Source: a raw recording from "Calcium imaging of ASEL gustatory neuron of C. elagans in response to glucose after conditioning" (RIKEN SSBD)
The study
Adult worms were kept overnight on NaCl-free plates with 100 mM glucose (conditioned) or without it (naive), then held in a microfluidic device while glucose at the nose was stepped down and back up. Groups are naive wild type (control), conditioned wild type and conditioned unc-13(e51), a mutant defective in synaptic transmission.

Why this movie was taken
It is one recording of the conditioned unc-13(e51) group, made for comparison with the other groups and not chosen for what it shows. It shows the head of one adult with the FRET indicator YC2.60 in ASEL. Panels show the same field: left CFP, middle YFP (shared grey scale), right YFP/CFP ratio, which rises with calcium, from blue (1.5 or less) to red (4.1 or more). 241 frames, about 0.544 s apart, 0 to about 131 s; 0.4 µm per pixel. Glucose is 15 mM, then 0 mM from about frame 101 (54 s), then 15 mM from about frame 201 (109 s); switch frames are inferred from the protocol. There is no motion, bleaching or bleed-through correction. Movement and focus change brightness, and colour at dim edges or in autofluorescent tissue is not a calcium readout.

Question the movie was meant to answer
Does the YFP/CFP ratio in ASEL change around either glucose switch in a conditioned unc-13 mutant, and if so when and in which direction?

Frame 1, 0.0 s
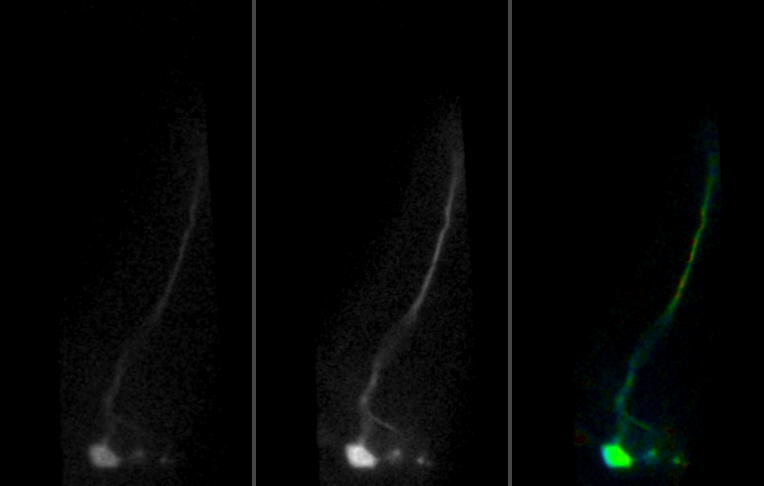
ASEL, the left cell of the ASE gustatory pair, samples chemicals at the nose and converts them into calcium changes and synaptic output. Its cell body lies at the posterior end of the field, and its long dendrite runs forward toward the nose, where the sensory cilium should sit, although the dendrite fades before the tip can be resolved. A fine process meets the dendrite a little ahead of the soma, and a row of spots runs sideways from the soma. In other work, almost all amphid axons leave through the amphid commissure and enter the nerve ring from its ventral side (PMC6748829), so the spots could be the outgoing axon and the fine process its return through the ring, but this frame does not show them joined.

In other work, rising NaCl opens cGMP-gated channels in ASEL's cilium, and the resulting depolarization opens voltage-gated calcium channels that carry the signal to the soma (PMC6401061). Here glucose is the stimulus, after overnight exposure without salt. UNC-13 primes synaptic vesicles for fusion, so its loss strongly reduces fast synaptic input from other neurons. A surviving response would favour ASEL's own sensing, though neuropeptides or gap junctions could still contribute.

ASEL is now in 15 mM glucose, about 54 s before removal. The soma's YFP/CFP ratio is near mid-scale, giving a baseline but not an absolute calcium level. The higher ratio along mid-dendrite rests on dim CFP and may not mean higher calcium there. One frame cannot show whether the cell is quiet.

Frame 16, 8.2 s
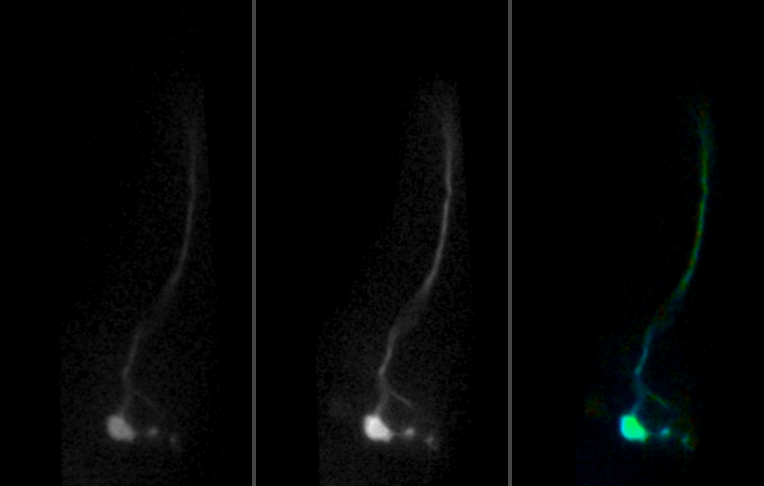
ASEL's calcium probably settles under constant glucose. The soma's YFP/CFP ratio falls by about an eighth, from about 2.8 to 2.4, during the first 4 s, then hovers at the new level with small fluctuations. No switch is due for another 46 s, so this is drift in the baseline and not a response to glucose removal.

The mid-dendrite's high-ratio patches also fade. A cell-wide fall in calcium would do this, for example if resting channel activity declined after illumination began or handling ended. CFP brightens while YFP dips slightly, as reduced FRET would do; YFP bleaching would look similar, and the head is also bending and shifting forward, changing focus, so the cause stays open. With UNC-13 lost, reduced fast synaptic input makes a network-driven change less likely, but one animal cannot test that.

A thin link now joins the soma to the nearest bright spot, suggesting that the spot belongs to an ASEL neurite, possibly axonal, and not to other tissue.

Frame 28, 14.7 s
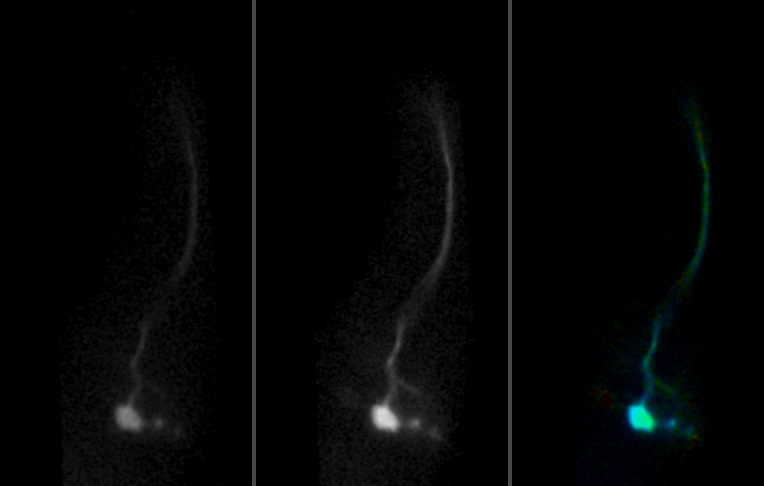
ASEL's resting ratio is still sliding in constant 15 mM glucose, so the plateau I described in the last note did not hold. The soma's YFP/CFP ratio falls unevenly to its lowest around 12.6 to 13.6 s, then partly recovers by 14.7 s, ending below where it began. The late rebound is about the size of the earlier fluctuations, so I would not call it a calcium transient. Slowly declining resting calcium entry could explain the trend, but so could YFP bleaching, and the proximal dendrite is too dim to decide.

The soma shifts toward the nose and the dendrite flexes more sharply just ahead of it, as if the head tissue were slightly compressed. Strong unc-13 mutants are nearly paralysed in other work, so this is probably residual muscle contraction or pressure in the device. The uneven ratio across the soma may reflect that movement rather than local calcium. The drift matters for what follows, because a response at about 54 s must stand out from this falling baseline.

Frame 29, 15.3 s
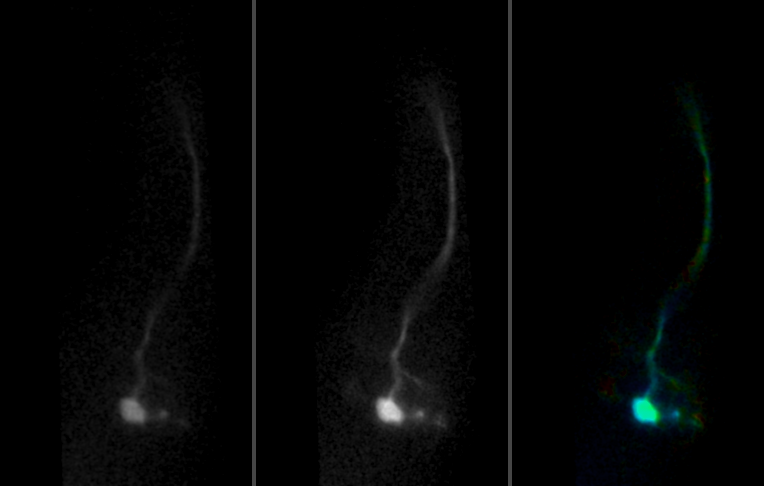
ASEL is being carried by the head's movement, with no clear change in its calcium. In about half a second the soma, the proximal dendrite and the nearby bright spots shift together toward the nose, the soma by 3 to 4 µm, over a third of its width, while the distal dendrite barely advances and bows slightly outward. The tissue around the soma is therefore moving relative to the front of the head, so the flexible dendrite has to bend. Residual muscle contraction remains plausible in this mutant, but slow flow or pressure in the device could also do it.

The soma's YFP/CFP ratio stays close to its last value, so the small rebound has not grown into a calcium transient. Its higher-ratio rim keeps to the same side, as a slight channel offset would produce, and is not evidence of local calcium entry. Patchy changes in the dim mid-dendrite coincide with the bending and probably reflect focus.

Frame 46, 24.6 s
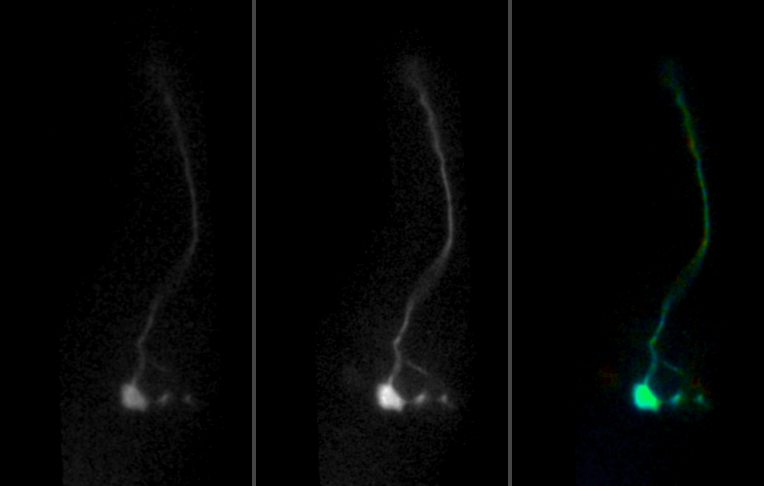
ASEL's resting calcium probably dips and then recovers while glucose stays constant. The soma's YFP/CFP ratio rises slightly at 16.9 s, falls to a low near 19.6 s, then climbs over about 5 s to finish above its 15.3 s level. The proximal dendrite is also lower at 19.6 s and partly recovers. YFP bleaching alone cannot reverse this way, so the steady downward slide I described earlier is better read as a wandering baseline.

No switch is due for about 30 s, so this is not a response to glucose removal. Fluctuating calcium entry through ASEL's own channels is one possibility, and reduced fast synaptic input in unc-13 would favour it. However, the soma also moves forward by roughly half its width and the distal dendrite sharpens, so changing focus or channel alignment may contribute.

The link between soma and neighbouring spots is clearer, strengthening their assignment to ASEL. A response near 54 s must exceed this spontaneous variation.

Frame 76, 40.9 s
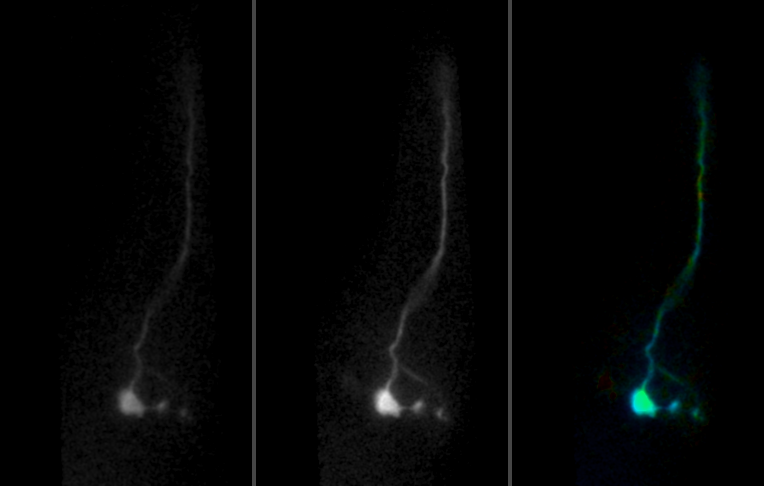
ASEL's calcium probably keeps fluctuating while glucose is constant. The soma's YFP/CFP ratio dips at 27.3 s, rebounds by 30.0 s and stays raised for about 5 s, reaching its highest of this interval near 33.8 s. It then eases to a second, shallower low near 38.2 s, with little recovery by 40.9 s. The proximal dendrite broadly follows it. A shared change fits small voltage swings spreading through the cell and opening calcium channels; in other work ASEL's dendrite carries depolarization actively with the L-type channel EGL-19, whereas its partner ASER is nearly isopotential (PMC6401061). With UNC-13 lost, ASEL's own conductances are a plausible source, but not demonstrated.

The soma moves toward the nose until about 30 to 33 s, then retreats, and the distal dendrite straightens. Position along the head alone does not explain the ratio, because the soma sits at nearly the same place at 27.3 and 35.5 s but reads lower at 27.3 s. Changing focus or illumination could still contribute.

ASEL therefore nears the switch, about 13 s away, on a varying baseline, so a modest rise at 54 s would be ambiguous.

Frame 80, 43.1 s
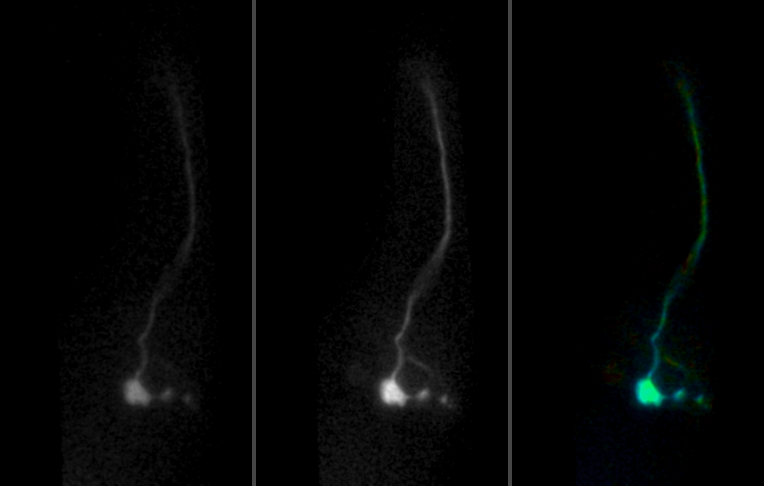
ASEL's calcium probably begins rising again while glucose is still constant. The soma's YFP/CFP ratio climbs over about 1.5 s to 42.6 s and is largely held at 43.1 s, with the proximal dendrite shifting the same way. Glucose removal is about 11 s away, so this looks like another upswing of the unstimulated baseline, perhaps from calcium entry through ASEL's own channels.

The fine neurite ahead of the soma shows a larger apparent rise, strongest at 42.6 s, but its CFP is too dim to show that calcium rose more there. It now curves back toward the bright spots, so the spots and this process may be one axon looping into the nerve ring and crossing the dendrite in projection, not branching from it.

Meanwhile the nose swings sideways, bowing the distal dendrite, and the soma moves forward by about a third of its width. Residual muscle activity or device flow could do this, and the accompanying focus change may contribute to the ratio rise.

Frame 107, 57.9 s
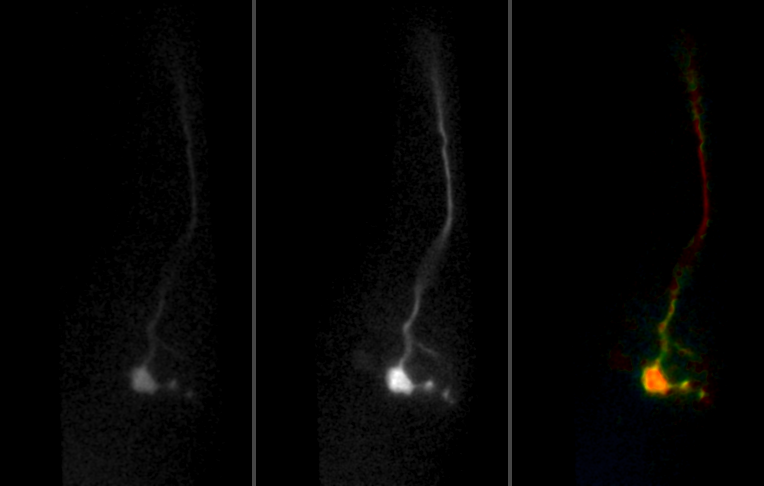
ASEL responds to glucose removal with a large calcium rise, the first change to stand clear of its wandering baseline. The upswing I noted at 43.1 s peaks within about a second and reverses: the soma's YFP/CFP ratio is low by 47.5 s, partly recovers, and is low again by 54.0 s. It then turns up at the inferred switch, jumps by 55.1 s from about 2.3 to 3.1, and reaches roughly 3.8 by 57.9 s, with a time constant near 1 s. CFP dims while YFP brightens, as increased FRET predicts, and the soma barely moves between 52.9 and 55.7 s, so movement is a poor explanation.

The dendrite and putative axon rise too, so depolarization probably opens voltage-gated calcium channels across the cell. The dendrite and soma both jump in the same frame interval, so any spread from nose to soma is too fast to see here. The distal dendrite reads above the soma, but it did so before the switch as well, where its CFP is dim.

With UNC-13 lost, ASEL's own sensing is the likelier source, though neuropeptides, gap junctions, or osmotic or flow changes at the switch remain possible.

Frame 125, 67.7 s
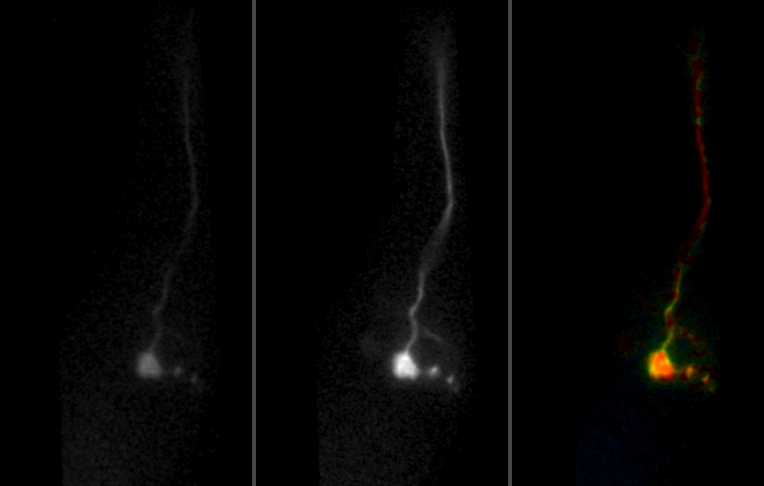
ASEL holds its calcium high after glucose removal, so the response is a sustained plateau and not a brief spike. The soma's YFP/CFP ratio eases back around 61.1 s, climbs again to its highest of this interval at about 64.4 to 66.0 s, and remains high at 67.7 s, some 13 s after the inferred switch. These swings are modest, resembling the pre-switch fluctuations now riding on a higher level.

Continued depolarization probably keeps calcium channels open, with entry roughly balancing pumping and buffering. YC2.60 binds calcium tightly, so slow release or partial saturation could also flatten the signal. The neurites stay high too, but are too dim to rank against the soma.

The nose swings and returns while the soma barely moves until after 66.0 s, when it shifts forward, so movement does not explain the plateau. A response lasting this long despite lost UNC-13 makes prolonged fast synaptic drive less likely, but does not exclude neuropeptides or gap junctions.

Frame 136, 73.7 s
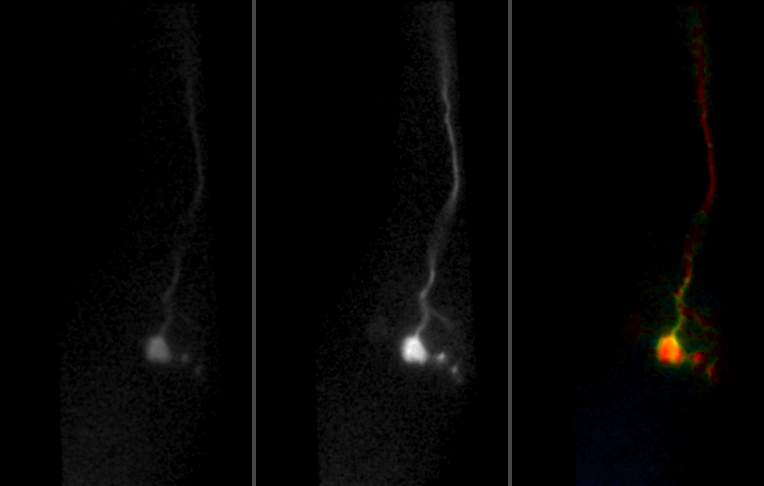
ASEL's calcium probably falls briefly and rebounds while glucose is absent, so the response is an active, fluctuating plateau. The soma's YFP/CFP ratio drops sharply by 68.8 s, starts recovering at 69.9 s and is back near its earlier level by 71.0 s. It is still high at 73.7 s, about 19 s after the inferred switch. The proximal dendrite and putative axon dip with it, as a brief repolarization closing calcium channels across the cell would produce, with renewed depolarization restoring entry.

The dip weakens my suggestion that slow release or saturation of YC2.60 flattens the plateau, since the ratio can still fall within about a second. That speed is brisk for such a tight binder, so a focus or illumination change may contribute, although the soma barely moves during the dip; most of its advance toward the nose comes after 71 s. Recovery without another scheduled switch suggests that the drive persists. ASEL's own conductances could generate it without UNC-13, but this is not shown.

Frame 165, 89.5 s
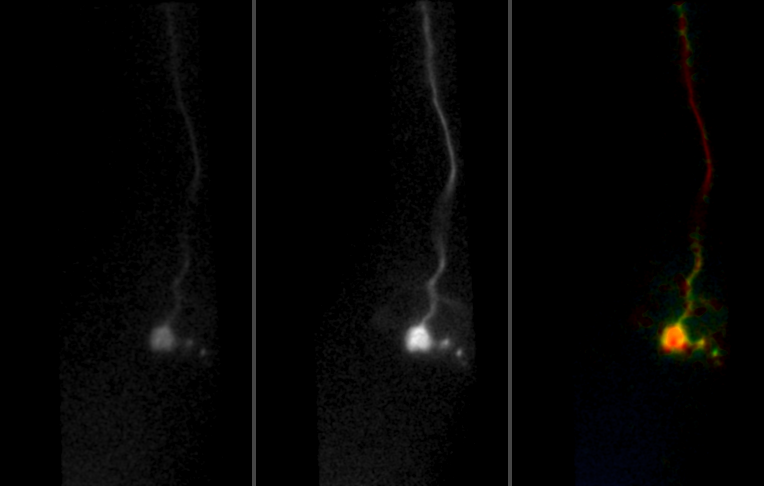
ASEL keeps its calcium high about 35 s after the inferred glucose removal, but the plateau still breaks briefly. The soma's YFP/CFP ratio is highest around 76.4 to 77.0 s, slips by about 79.7 s and recovers by 81.9 s. It then dips clearly at 84.6 to 85.7 s, to about 3.55, as deep as the fall near 69 s, and is back by 86.8 s, ending slightly below its 73.7 s level. The proximal dendrite and axonal spots also read lower during the 85 s dip, consistent with another brief repolarization shared across the cell. The soma hardly moves during it, but focus may add to these changes.

Such persistence probably needs continuing depolarization and calcium channels that inactivate little, because each dip ends without any scheduled switch. The slight late easing could be slow adaptation or YFP bleaching. The spots of the putative axon fall more by 89.5 s, but are too small and dim to show separate axonal regulation.

UNC-13 is missing from ASEL too, so this calcium should drive little fast transmitter release. Lost inhibitory feedback from its partners might even help prolong the plateau, though only comparison with conditioned wild type could test that.

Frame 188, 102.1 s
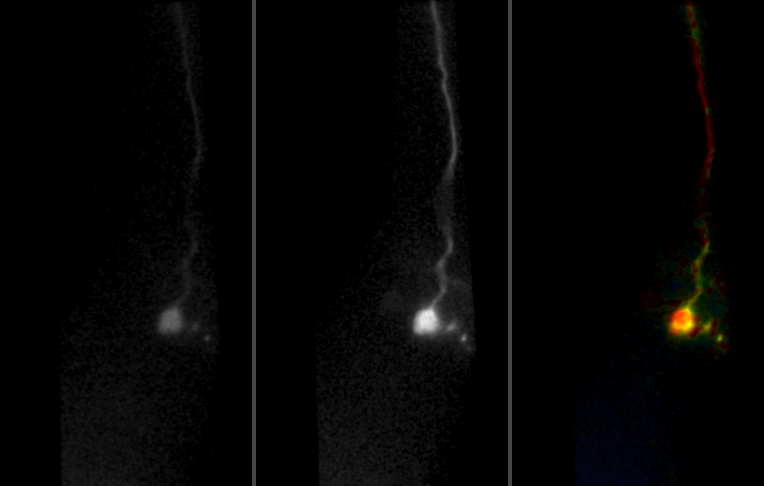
ASEL keeps its calcium generally high without glucose, but the plateau still swings. The soma's YFP/CFP ratio drops to a clear low at 93.9 to 94.4 s, recovers to its highest of the recording so far at 97.7 s, eases by 99.9 s, and rises again by 101.0 s before slipping at 102.1 s. The proximal dendrite also dips at 93.9 s and rises by 97.2 s, as voltage swings gating calcium channels across the cell would produce. Even the low lies far above the starting baseline, so ASEL probably repolarizes only partly.

The 97.7 s rebound weakens my suggestion that late easing reflects slow adaptation or bleaching. The nose swings aside as the ratio drops and stays displaced to about 96 s while the ratio is already recovering, and similar swings elsewhere in the plateau do not track the ratio, so movement alone fits poorly; focus or illumination may still contribute.

With UNC-13 lost and no switch due, intrinsic conductances are a plausible source. When glucose returns in about 7 s, a real decrease must outlast or exceed this dip.

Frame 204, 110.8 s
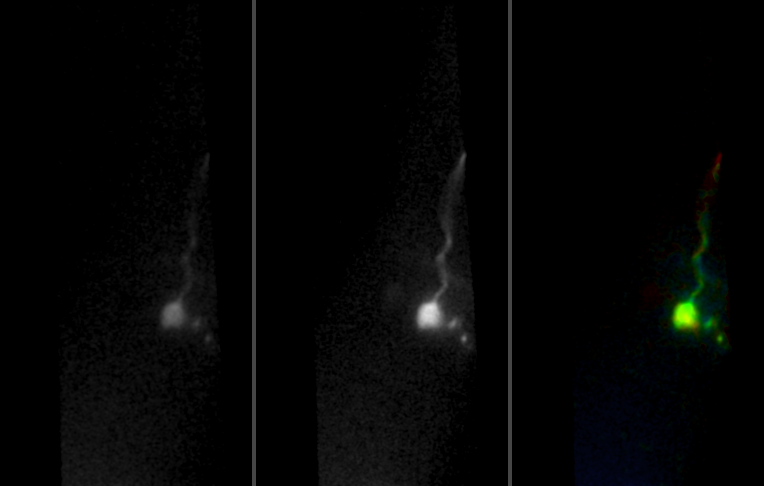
ASEL's high-calcium plateau begins to break down before glucose is due to return. The soma's YFP/CFP ratio falls slowly at first, then steeply to a low of about 3.1 at 106.4 to 107.0 s, more than 2 s before the inferred switch and still well above the starting baseline. CFP rises as YFP falls, as lost FRET predicts. The ratio climbs partway back by 109.2 s, then drops again from that moment, reaching about the earlier low by 110.8 s. The proximal dendrite broadly follows, as repeated repolarization closing calcium channels would produce.

The second fall starts at the inferred switch and has the direction expected if glucose suppresses ASEL, mirroring the rise on removal. However, the first fall was just as deep without a scheduled stimulus, so only a sustained low would make a convincing response. An early switch fits poorly with the rebound.

The head swings strongly from about 102.6 s, carrying the distal dendrite sideways out of the imaged area by about 105 s. The soma moves little and the dendrite stays outside during the rebound, so movement does not readily explain both falls. The nose may have met slightly different fluid as it swung, but that is a guess.

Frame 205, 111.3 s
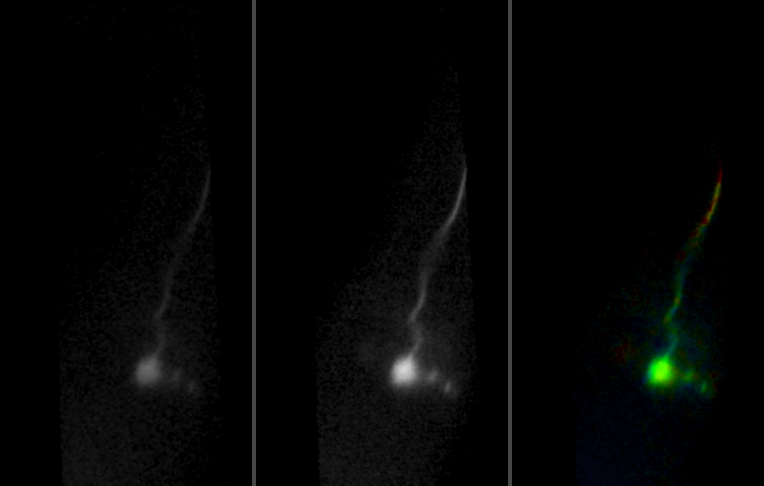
ASEL is pulled abruptly backward as the head tissue shifts, while its calcium stays low or falls slightly further. Within about half a second the soma retreats from the nose by roughly 25 µm, nearly three of its own widths, carrying the nearby putative axonal spots with it. The visible front of the dendrite moves little, so the kinked dendrite is drawn out straighter. Release of muscle contraction could do this, as could a pressure change in the device, about 2 s after the inferred switch.

The soma's YFP/CFP ratio reads lower, continuing the drop at 110.8 s and fitting suppression by returning glucose. However, CFP dims, whereas reduced FRET alone should brighten it, so blur or focus probably contributes and this step is weak evidence for falling calcium.

The dendrite is still cut off where it crosses the field's edge, so the nose remains outside the imaged area and its position cannot be followed.

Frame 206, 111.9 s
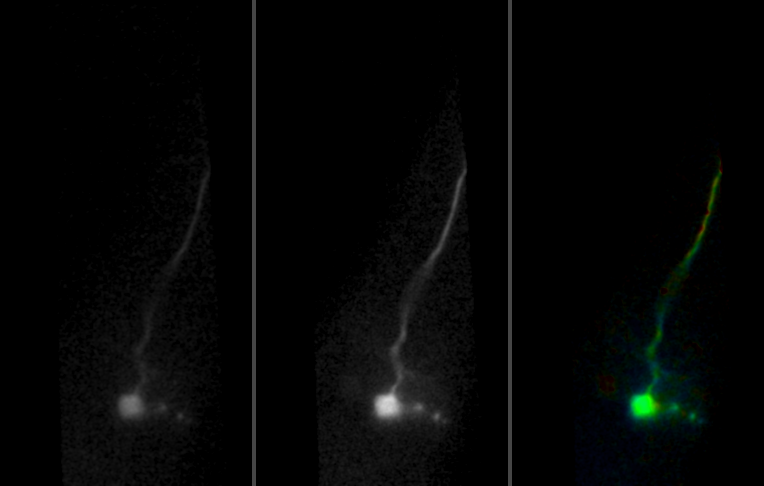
ASEL's calcium probably falls further, about 2.5 s after glucose is inferred to have returned. The soma's YFP/CFP ratio steps down again to about 2.8, now below the last two values, and the putative axonal spots read lower too, while the proximal dendrite changes less. Unlike the previous step, CFP brightens much more than YFP, which recovers only a little as the soma's outline sharpens. Compared with 110.8 s, before the jump, CFP is higher and YFP lower, which is what lost FRET predicts, so this step is better evidence for falling calcium. Glucose may be closing the depolarizing drive that its removal opened, letting voltage-gated calcium channels shut while pumps clear calcium. With UNC-13 lost, ASEL's own sensing is the likelier route. The ratio must still stay low, because it rebounded from the 106.4 s dip.

The soma also retreats by nearly two more of its widths from the nose and the dendrite straightens further, so the movement continues across both steps. The sharper outline means focus may contribute, and the high-ratio rim facing the axon probably reflects channel misalignment.

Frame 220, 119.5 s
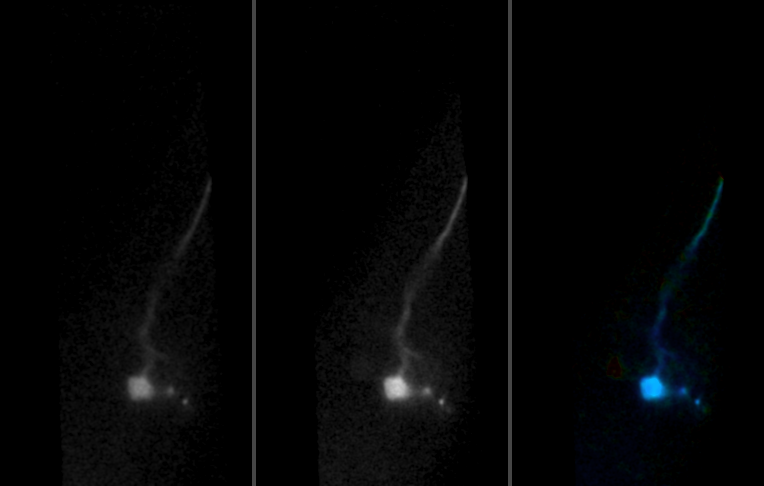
ASEL's calcium falls steadily after glucose returns, and this sustained decline is the convincing off-response that the 106.4 s dip was not. The soma's YFP/CFP ratio drops at every step from 111.9 to about 118.4 s, then nearly levels off by 119.5 s, about 10 s after the inferred switch, without rebounding. The dendrite and putative axon fall too, as repolarization closing calcium channels across the cell would produce. The distal dendrite still reads higher, but its CFP is too dim to show a lag.

The decline probably combines reduced entry with pump clearance and slow calcium release from YC2.60. The ratio ends well below its near mid-scale start, so glucose may be hyperpolarizing ASEL below rest after its long activity, although accumulated YFP bleaching could lower the endpoint.

After a brief further retreat, the soma moves back toward the nose while the ratio keeps falling, so movement explains the decline poorly. With UNC-13 lost, ASEL's own sensing remains the likelier source, though peptides or gap junctions are not excluded.

